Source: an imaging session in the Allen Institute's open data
# In a resting mouse's visual cortex, a familiar picture first quietens the cells that fire between pictures

One expects a flashed picture to set off a burst of activity in primary visual cortex. In this patch of 128 excitatory neurons, a well-known picture usually began by doing the opposite. While the mouse rested, activity fell by about half just after the picture appeared, and peaked only after the picture had gone. A minority of cells that were active in the grey gaps between pictures shut down, and for a moment no others took their place.

Two things filled that early silence: a change of picture, and running. A wide pupil at rest may have gone part of the way. And some cells that stayed almost mute through the hour of pictures fired dependably once a film began. The session shows a sparse circuit in which timing, locomotion and even the resting position of the eye influence which few cells respond.

## The circuit and the experiment

The cells lay 175 µm deep, in layer 2/3 of primary visual cortex (V1), in a field about 350 by 400 µm. Pyramidal cells in this layer combine input from layer 4 with local and feedback input, and send the result to other cortical areas. Several kinds of inhibitory neuron control them. Parvalbumin (PV) cells mainly inhibit the cell body, somatostatin (SST) cells mainly inhibit the dendrites, and VIP cells inhibit SST cells. None of these was recorded, so every statement below about inhibition is an inference.

The mouse, a six-month-old female, had been trained to lick when a repeating picture changed. She had seen the same eight natural pictures in 56 earlier sessions. On this day the spout was withdrawn and she only watched. Pictures appeared for 250 ms, separated by 500 ms of grey. One hour held 4,607 flashes, including 353 changes, plus 199 omitted flashes. Five minutes of grey came before and after, and ten repeats of a 30-second film ended the session. She rested through 81% of the flashes and ran through about 11%.

The cells carried the calcium indicator GCaMP6f and were imaged 31 times a second. Activity is given as calcium transients per cell per minute. A transient probably marks a burst of spikes, and many single spikes are missed. By this measure the circuit was very quiet. The median cell produced 0.6 transients a minute. On average 1.7 of the 128 cells fired in each cycle of flash and gap, and in 31% of cycles none did. Ranges in brackets and error bars are 95% intervals within this session.

## 1. Three sets of cells take turns, and the first step is suppression

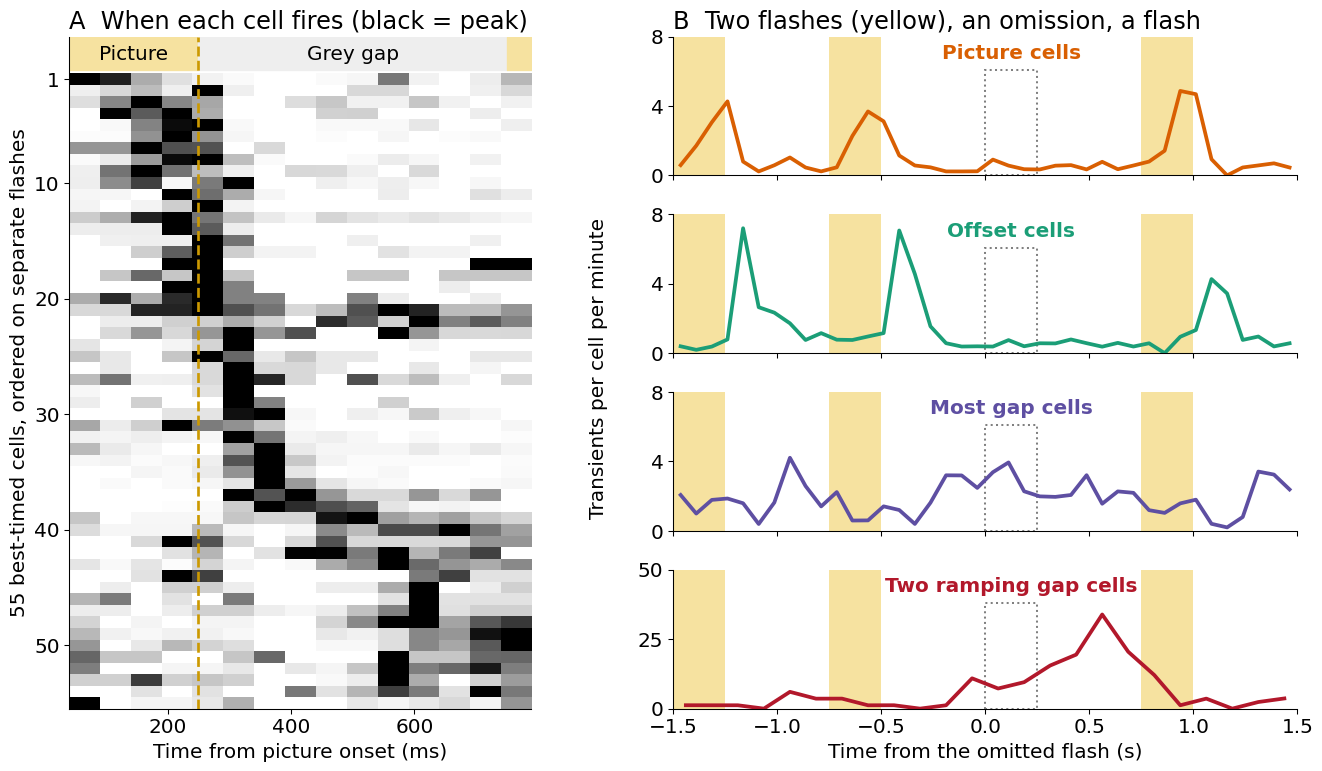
Seventy-seven cells fired at a consistent moment in the cycle. Thirty-five "picture cells" peaked while the picture was up or just as it ended, typically about 215 ms after onset. Only two of them peaked before 150 ms. Twenty "offset cells" peaked about 65 ms after the picture vanished. Twenty-two "gap cells" peaked deep in the grey, around 615 ms after onset. The borders are a convenience, and the first two groups run into each other. But timing was a stable trait: of 47 cells that could be timed in two separate halves of the flashes, 43 fell in the same group both times.

At rest, a repeated picture lowered the population rate from 0.94 just before onset to 0.43 at 80–160 ms. The rate then rose to 1.65 at 200–360 ms, and fell almost as low again at 400–480 ms, before the gap cells resumed. The early dip appeared for seven of the eight pictures and in both halves of the hour, and was absent when the picture was omitted. It survived, as a fall of one third, when the surrounding neuropil (the glow of nearby axons and dendrites) was fully subtracted and transients were detected afresh.

Gap cells produced nearly all of the dip, and five of them more than half. The rate of the best-timed gap cells collapsed from 4.2 to 0.45, while the other cells barely moved, from 0.51 to 0.43. So few other cells fired at baseline that any suppression of them would be hard to see.

The likely mechanism is fast inhibition that outweighs the picture's excitation for the first 150 ms or so. Gap cells lose their ongoing activity, and picture cells reach bursting only late. Familiarity may contribute. In mice performing this task, familiar pictures recruit fewer excitatory cells than novel ones and suppress VIP cells, which could leave SST inhibition unopposed (Garrett and colleagues, eLife, 2020). No novel pictures were flashed here, so that link is untested.

## 2. Gap cells carry a brief trace of the last picture, and two ramp up through omissions

Gap cells made up 17% of the population and produced 32% of its transients. They were also the most active group on the long grey screen after the pictures, at 2.1 transients a minute during rest, against 0.7 for picture cells and 0.4 for offset cells. On the grey screen before the pictures they fired at only 0.75, little more than picture cells.

Their firing in the gap depended on what had just been shown. Roughly 250–550 ms after a picture ended, they fired at 6.0 if it had been one of their two preferred pictures and at 2.3 otherwise, with preferences taken from separate flashes. These were new transients, fired on an identical grey screen. Omissions suggest that the trace soon fades. From about 0.55 to 1.3 s after the last picture, the 2.6-fold preference (2.2–3.0) had shrunk to 1.2-fold (0.8–1.7), or 1.5-fold without the two cells described next.

Gap cells as a group fired about 1.2 times as often in an omission as in an ordinary gap, but the average hid two behaviours. Two cells ramped up to an average rate of 19, four times that in ordinary gaps (3.1–5.1), and peaked about half a second after the picture was due. The same two stood out in separate halves of the omissions and with the neuropil fully subtracted. The other twenty carried on or slackened, at 2.4 against 3.0. Picture cells and offset cells stayed quiet, while the neuropil brightened steadily.

Rebound from suppression is the simplest account of most gap cells. Each picture would inhibit them, and they would then rebound to a degree that depends on the picture. Stimulus-inhibited cells that recover between stimuli occur even in naive mice given unpredictable timing (Huang and colleagues, Science Advances, 2026). The two ramping cells did more than recover, reaching five times their rate on the later grey screen. In the active task, VIP cells ramp up through omissions and about 2% of excitatory cells respond to omissions (Garrett and colleagues, 2020), so disinhibition is one guess. A fixed rhythm cannot separate a slow rebound from a signal of failed expectation.

One gap cell, the most extreme in the field, changed markedly. About 32 minutes into the pictures, its rate rose from 2.6 to 12.8 and stayed high on average, while the other cells together went from 1.01 to 1.05. The rise held at matched pupil size and gaze, and the cell's baseline brightness was much the same afterwards. A lasting change in its excitability or inputs is one guess.

## 3. Running turns the early dip into excitation

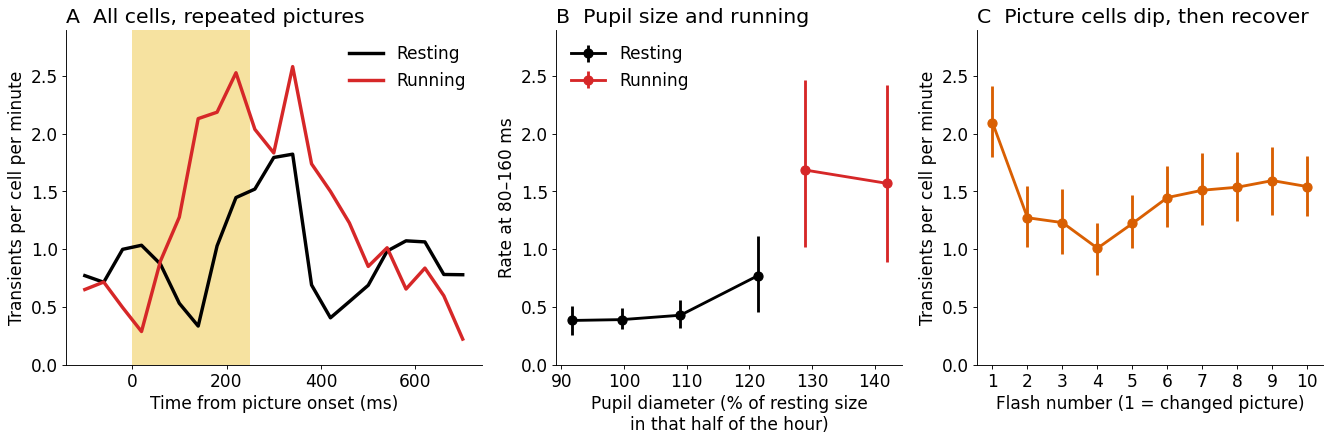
When the mouse ran, the same repeated pictures raised activity from the start. At 80–160 ms the population fired at 1.69 instead of 0.43, a 3.9-fold difference (2.6–5.5). Over the whole cycle the gain was only 1.4-fold (1.2–1.7), because running also moved activity in time. Of 20 picture cells active enough in both states, 18 fired earlier during running, by a median of 29 ms across the group. The best-timed gap cells went the other way, falling from 4.0 to 2.3 in the gap. Running thus shifted the circuit's output from the grey interval towards the picture.

Arousal may account for part of this. The resting pupil stepped up by 22% near mid-session, so its size is best judged within each half of the hour. When it was over 15% wider than usual, the early rate at rest was 0.77 rather than 0.40, with no rise over the whole cycle. This 1.9-fold effect (1.2–3.1) came mainly from the first half and was uncertain with the neuropil fully subtracted. Running gave a further 2.2-fold (1.3–3.8), but came with a still wider pupil, so movement and arousal cannot be fully separated.

The running effect held for seven of the eight pictures, although its size varied widely among them. It was unchanged without the first five minutes, when running was most frequent, and was still about threefold on the running flashes with less brain movement. A few cells contributed heavily, but it remained 2.8-fold without the five most affected.

Electrical recordings have shown that locomotion makes V1 responses more sustained and lets their tuning emerge sooner (Horrocks and colleagues, Nature Communications, 2024). A more sustained discharge would be easier to see with calcium, and could fill the dip found here. Release from SST inhibition through VIP cells is one candidate cause. It is probably incomplete, since running can increase SST responses to large stimuli and may also strengthen feedforward input (Dipoppa and colleagues, Neuron, 2018).

## 4. A change brings an early response, then a lull of a few seconds

A changed picture also filled the dip. At rest it produced an early rate of 1.17, which is 2.7 times that for a repeat (2.0–3.6), or 1.8 times with the neuropil fully subtracted. Five cells supplied over half of the increase. Yet over the whole cycle, the population fired hardly more to a change than to a picture on its seventh or later flash, a ratio of 1.09 (0.96–1.24). The pupil did not reliably widen either. In this unrewarded session, a change mainly altered when the cells fired.

A few cells did adapt strongly. Four of 26 well-driven picture and offset cells answered about half of the first flashes of their preferred picture, but only 17–25% of late repeats.

The surprise was that activity did not keep declining with repetition. The best-timed picture cells fired at 2.0 on the first flash, sank to 1.0 on the fourth, and climbed back to 1.6 by the seventh, 4.5 s after the change. Across all cells, the third and fourth flashes drew 17% less activity than late repeats (7–25%). This lull appeared in both halves of the hour and during rest alone, with no difference in pupil size or running speed. The neuropil showed it too, clearly for four pictures and weakly or not at all for the others.

Fatigue of excitatory synapses alone would not produce a recovery while the same picture continues. Two processes with different speeds could: excitation that weakens within one flash, and inhibition that is freshly recruited by the new picture and wears off over several seconds. V1 pyramidal cells are known to show both depressing and sensitizing adaptation, governed by different interneurons (Heintz and colleagues, Nature Communications, 2022). Whether those circuits cause this lull is a guess. It could also be learned, since in training these were the seconds for collecting the reward.

## 5. Eight cells carry much of the picture's identity

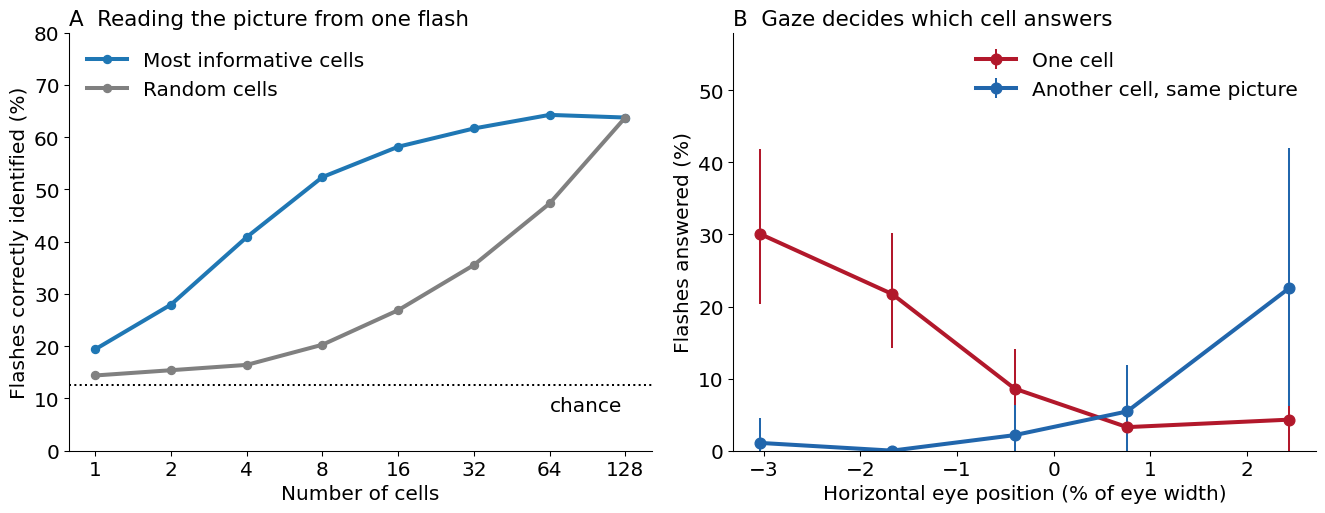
Seventy cells distinguished among the pictures, but they did so unreliably. The median selective cell produced a transient on just 3% of the flashes of its preferred picture. The most dependable cell managed 30%.

Together the cells did much better. Their fluorescence identified the picture on 64% of single held-out flashes, where chance is 12.5%. Accuracy was 73% during running and 63% at rest, and was steady across the hour. Averaging seven flashes raised it to 86%. Signal left over from earlier flashes of the same picture helped, for on a picture's first flash accuracy was 53%. Detected transients alone gave 40% overall and 46% on first flashes.

The information was very unevenly shared. The eight most informative cells, chosen on separate flashes, reached 52%. Sixty-four randomly chosen cells reached 47%. With transients alone the two sets tied, at just under 30%. A downstream neuron could gain as much from a few well-chosen connections as from many indiscriminate ones. Such concentration is expected if a high threshold admits only the cells whose inputs closely match a picture.

The cells formed no visible map. Similarity of picture preference was unrelated to distance (correlation 0.02). Shared flash-to-flash fluctuations were weak, with correlations near 0.01 at all separations beyond 25 µm. They were about twice as strong between cells preferring the same picture as between other selective cells, 0.022 against 0.011. This fits the intermingled layout of mouse V1, where similarly tuned cells tend to share connections.

## 6. A small part of the unreliability comes from where the eye rests

The eye did not hold one position. During rest it shifted and drifted horizontally over about 7% of the width of the eye opening, which was enough to change which cells responded.

Of 31 selective cells with enough responses to test, 12 depended on horizontal eye position, after allowing for pupil size, vertical gaze, elapsed time and brain movement. Only four depended on pupil size by the same standard. Among the 12, the chance of responding typically differed threefold between the outer thirds of the gaze range. The direction of the effect agreed between the two half-hours in 26 of the 31 cells.

Nine cells favoured one side and three the other, which argues against a common change in gain. The figure shows the two strongest cases, which preferred the same picture. As the eye moved across its range, one fell from answering 30% of flashes to 4%, while the other rose from 1% to 23%.

The plain explanation is that an eye movement slides a different part of the picture over each cell's receptive field. Receptive fields were not mapped, so a direct eye-position signal cannot be excluded. Either way, a little of the apparent noise, at most about a tenth of a cell's flash-to-flash variance, is an orderly response to something the experiment left uncontrolled.

## 7. The film calls on different cells

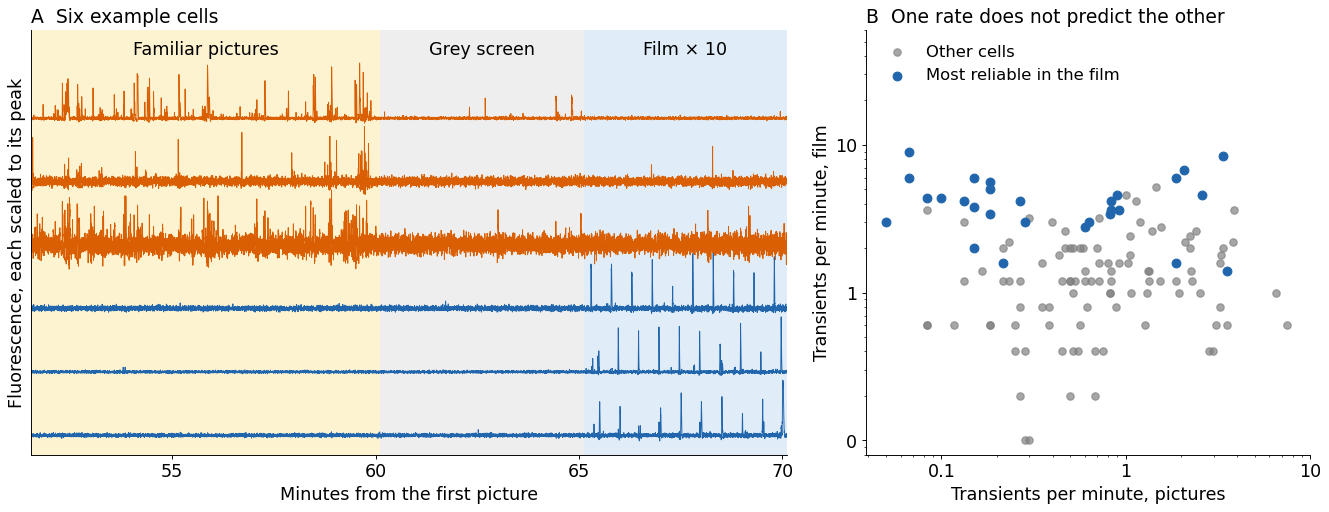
Three cells that produced only 4, 5 and 11 transients in the whole hour of pictures each fired at their own moment of the film on at least nine of its ten repeats. At least 17 cells did so on seven or more repeats. The population identified which of the film's 30 seconds was playing with 66% accuracy, against a chance level of 3%.

A cell's activity during the pictures said essentially nothing about its activity in the film. The rank correlation was −0.03. By comparison, the last five minutes of pictures matched the preceding 55 minutes with a correlation of 0.79.

A shift of focus is unlikely, because the pattern of baseline brightness across cells was almost identical in the two periods. Running does not explain the reshuffling either, since picture responses during running predicted film activity just as poorly (0.10). Selection may exaggerate it, because a cell had to be active at some point to be found at all. Even among the 80 cells clearly active during the pictures, however, the correlation was only 0.14.

The film also doubled the overall rate, from 1.1 to 2.1, but this is weaker evidence. The mouse ran through half of it with a very wide pupil. Comparing running with running left an advantage of only 1.1- to 1.7-fold, depending on how transients were detected.

The quiet cells were therefore not simply weak cells. Most probably they are narrowly tuned, and eight still pictures rarely contained the shapes or motion they needed. Long familiarity may have suppressed their picture responses further, but this session cannot separate familiarity from content.

## What this session can and cannot say

These results come from one plane in one mouse on one day. The time windows and cell groups were drawn after seeing the responses, and running and gaze were observed rather than controlled. A faint leak of screen light confirmed the stimulus timing to about one imaging frame. Calcium still favours bursts, so a brief early volley of single spikes could be hidden inside the dip.

Within those limits, the circuit's answer to a familiar picture was a sequence: gap cells stopped, a few picture cells fired late, offset cells followed, and gap cells resumed with a short-lived trace of what had been seen. Running and a change of picture each brought the response forward. Recording inhibitory cells and spikes under the same conditions would show whether they do so by lifting the same brake.

